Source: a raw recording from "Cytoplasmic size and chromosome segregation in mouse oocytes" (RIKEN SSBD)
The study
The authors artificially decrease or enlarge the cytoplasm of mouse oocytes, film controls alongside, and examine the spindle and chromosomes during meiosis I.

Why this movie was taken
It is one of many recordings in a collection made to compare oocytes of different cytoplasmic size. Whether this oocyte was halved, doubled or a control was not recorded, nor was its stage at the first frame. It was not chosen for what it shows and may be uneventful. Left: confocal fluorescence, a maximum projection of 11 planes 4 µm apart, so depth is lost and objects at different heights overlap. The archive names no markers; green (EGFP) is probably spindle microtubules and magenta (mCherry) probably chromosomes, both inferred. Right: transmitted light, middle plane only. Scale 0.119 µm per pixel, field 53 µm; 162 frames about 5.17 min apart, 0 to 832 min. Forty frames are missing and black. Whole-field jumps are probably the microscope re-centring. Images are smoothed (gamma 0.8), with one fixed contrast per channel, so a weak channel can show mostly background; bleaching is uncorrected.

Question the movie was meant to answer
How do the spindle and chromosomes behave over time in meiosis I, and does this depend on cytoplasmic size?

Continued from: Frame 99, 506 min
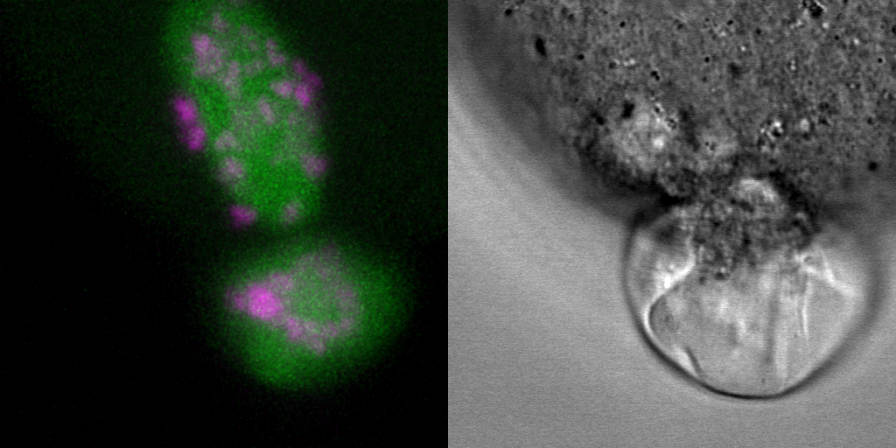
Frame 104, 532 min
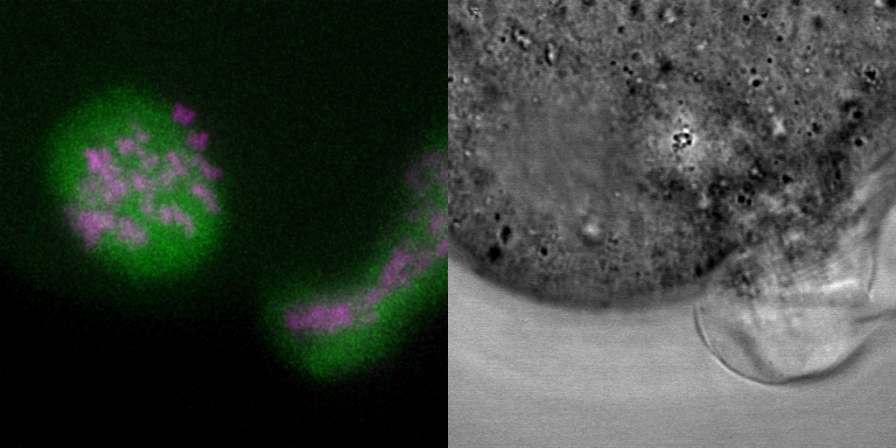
The oocyte begins gathering its chromosomes on the meiosis II spindle, which is still in prometaphase. At 512 min chromosomes were spread almost to the spindle end facing the polar body, and from 512 to 522 min two or three bodies lay just beyond the opposite end, off the microtubule signal. By 532 min most lie in a loose belt about 13 µm deep, with microtubules clear beyond both faces, probably as motors and kinetochore attachments move them toward the equator. Only two stay outside, now at the spindle's side; one looks cross-shaped, as expected of sister chromatids joined at the centromere. The microtubule ellipsoid shortens from about 29 to 24 µm and widens from 16 to 19 µm. Tilt could produce the shortening but not the widening, so some remodelling is likely. The spindle stays close beneath the cortex with blunt ends.

The polar body builds no evident spindle. It elongates past the field while its chromosomes string out over more than 25 µm. The marker fills the whole compartment and fades while the oocyte's spindle stays bright, so it is probably largely depolymerized, although dispersed microtubules cannot be excluded. Its gap from the oocyte's spindle grows from about 1 to 10 µm; rolling or deformation of the soft polar body probably contributes.

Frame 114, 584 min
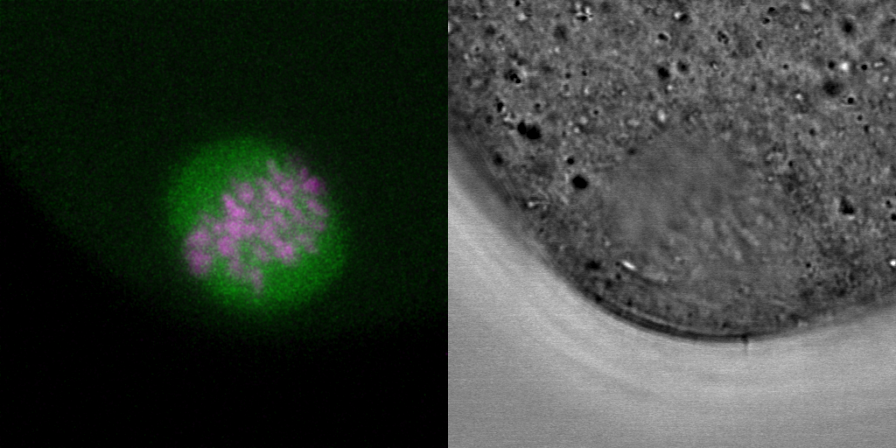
The oocyte brings its chromosomes onto the meiosis II spindle's equator without starting anaphase. By 543 min no body is clearly left outside the spindle, and by 558 min most form a band about 8 to 9 µm deep and 19 µm wide, with a broad microtubule cap on each face. One chromosome trailing toward a pole at 548 min is no longer distinct there, probably congressed by motors and kinetochore microtubules.

From 568 min the band opens to about 12 µm deep and the spindle outline rounds to about 21 µm, most likely because the spindle tips toward the viewer, so this is not good evidence of lost alignment. Only about 20 to 25 bodies separate, too few to test the doubled set given overlap.

One blunt spindle end obliquely faces the cortex, only 2 to 3 µm away, whereas mouse metaphase II spindles typically lie parallel to it. The polar body's gap from the spindle reaches about 19 µm by 543 min before it leaves view; the spindle may have slid along the cortex, though rolling is possible.

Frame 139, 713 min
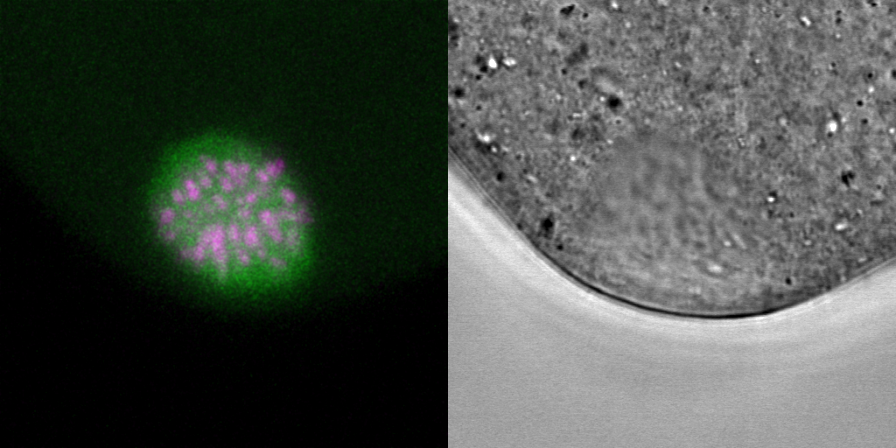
The oocyte holds its chromosomes on the meiosis II plate without starting anaphase for two more hours, consistent with metaphase II arrest. In mouse oocytes Emi2 blocks APC/C until fertilization, which probably explains the wait, though the arrest itself is not tested here.

By 625 min the plate is almost face-on: chromosomes form a rounded array about 19 by 16 µm, and many appear together in the single transmitted-light plane, so they share a similar depth. This supports tilt rather than lost alignment as the cause of the earlier widening. Roughly 35 bodies now separate, well above the 20 of a normal metaphase II oocyte, which supports a doubled set and a roughly equal first division.

That view persists to 672 min with the spindle's side facing the nearby cortex, so the end-facing orientation noted at 584 min was not stable. By 713 min two microtubule caps re-emerge as the spindle tips partly back. It stays within about 1 to 3 µm of the bulging cortex, probably held there by actin.

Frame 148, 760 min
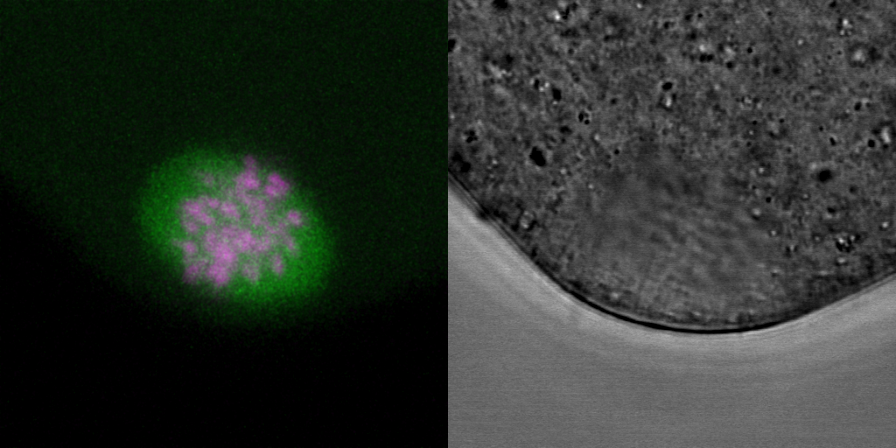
The oocyte still holds its chromosomes on the meiosis II plate, now more than three hours after they first aligned and nearly six hours after anaphase I. No sister sets move apart, so continued metaphase II arrest remains the best reading.

The main change is in spindle orientation. The two microtubule caps emerge gradually, and by 760 min each extends about 4 to 5 µm beyond the chromosomes, making an ellipse about 24 by 18 µm. The chromosome array narrows along that axis to roughly 12 to 14 µm and its bodies overlap more, while fewer are distinct in the transmitted-light plane. All this fits the spindle continuing to tip back toward the image plane, so the caps need not be newly grown and the lower apparent count is not chromosome loss. The array still looks deep, either from residual tilt or loose alignment.

The spindle's long side now lies along the nearby cortex, about 2 µm away, close to the usual mouse metaphase II arrangement. Its steady distance suggests a cortical anchor that still allows tilting, though rolling of the whole cell could also turn it.

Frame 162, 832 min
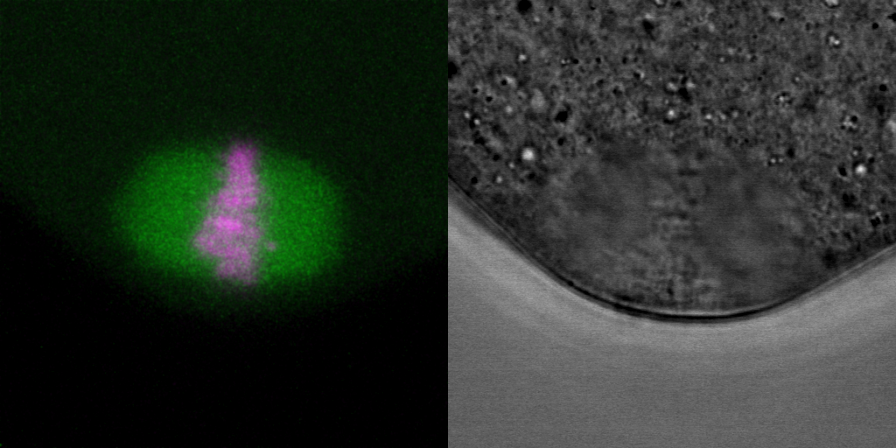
The oocyte ends the recording with its chromosomes aligned in metaphase II, about seven hours after anaphase I began, and no sister sets have separated. The spindle keeps tipping into the image plane. The plate looks deep and oblique until 785 min, but by 806 min it is nearly edge-on, about 5 µm thick and 16 to 17 µm across. That width matches the disc seen almost face-on at 625 min, so the depth noted at 760 min was mostly tilt, not loose alignment.

The spindle's projected length rises from about 24 to 27 µm, mostly through reduced foreshortening, since the caps emerge as the plate narrows. Its blunt, barrel shape suits poles built without centrioles. It lies along the cortex, still 2 to 3 µm away, the usual metaphase II arrangement.

At 832 min the plate's cortical half widens to about 7 µm, with one small body just off it. Slight twisting or chromosome oscillation could explain this; one frame cannot show lost alignment.

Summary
Mouse oocytes mature by dissolving the nucleus, building a centriole-free spindle around paired chromosomes, and shedding one homologue set in a polar body. This oocyte began with two germinal vesicles, probably after fusion of two cells. Both broke down almost together (16 to 26 min), as expected if active CDK1 spread through shared cytoplasm. The chromosome sets merged on one microtubule mass (52 to 103 min) that became bipolar, with bivalents aligning by about 212 min. They stayed on a tilting spindle whose side came from about 11 µm (212 min) to 4 µm (403 min) from the cell edge, through migration, cell rolling or both. Anaphase I began between 403 and 408 min, and the sets were about 30 µm apart by 419 min with no visible laggard. The spindle, lying along the cortex, then turned end-on as the neck closed (424 to 491 min), and the bridge signal vanished by 496 min. The oocyte rebuilt a spindle directly (by 506 min), aligned its chromosomes by 558 min, and held a plate about 5 µm thick, nearly edge-on, from 806 to 832 min, consistent with metaphase II arrest.

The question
The movie answers this partly. Behaviour over time is clear: one shared spindle forms (103 min), bivalents occupy a broad disc (212 to 377 min) and a band about 10 µm deep just before anaphase (393 to 403 min), and two sets part cleanly by 408 min, about 6.4 hours after nuclear breakdown. Dependence on cytoplasmic size is not answered. Two nuclei and about 35 to 45 chromosome spots, roughly twice the number in one-nucleus oocytes of the collection, suggest doubling, but cell volume was never visible and extra chromosomes would be confounded with extra cytoplasm. Two one-nucleus companions entered anaphase at about 420 and 570 min, so this oocyte's timing does not set it apart. Tilt and projection limit judgement of alignment and poles; correct segregation and checkpoint strength were not measured.

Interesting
First, two nuclei produced one bipolar spindle (0 to 103 min), so nearby chromosome sets may pool their organizing centres and Ran-GTP. The single spindle is clear; the mechanism is a guess. Fusing oocytes with nuclei at different separations, with and without Ran inhibition, would test it.

Second, the spindle entered anaphase alongside the cortex and swung end-on only during cytokinesis (413 to 429 min), giving a large polar body. One-sided furrowing may turn it, as in meiosis II (PMC8448345), and actin may push it outward after anaphase begins, as in normal meiosis I (PMC6168559). I am moderately sure it turned, but cell rolling could contribute. Labelled cortical actin and RhoA, whole-cell imaging and local ring inhibition would help.

Third, after the bridge was lost, microtubules regrew around the oocyte's chromosomes while the polar body's array dispersed (496 to 532 min). The polar body may lack organizing centres or CDK1 activity, but this is not a fixed rule: in one one-nucleus companion, a compact microtubule mass formed around the polar body's chromosomes. The contrast here is clear, its cause uncertain. A CDK1 sensor and pericentrin labelling, or injecting stable cyclin B into the polar body, could test it.

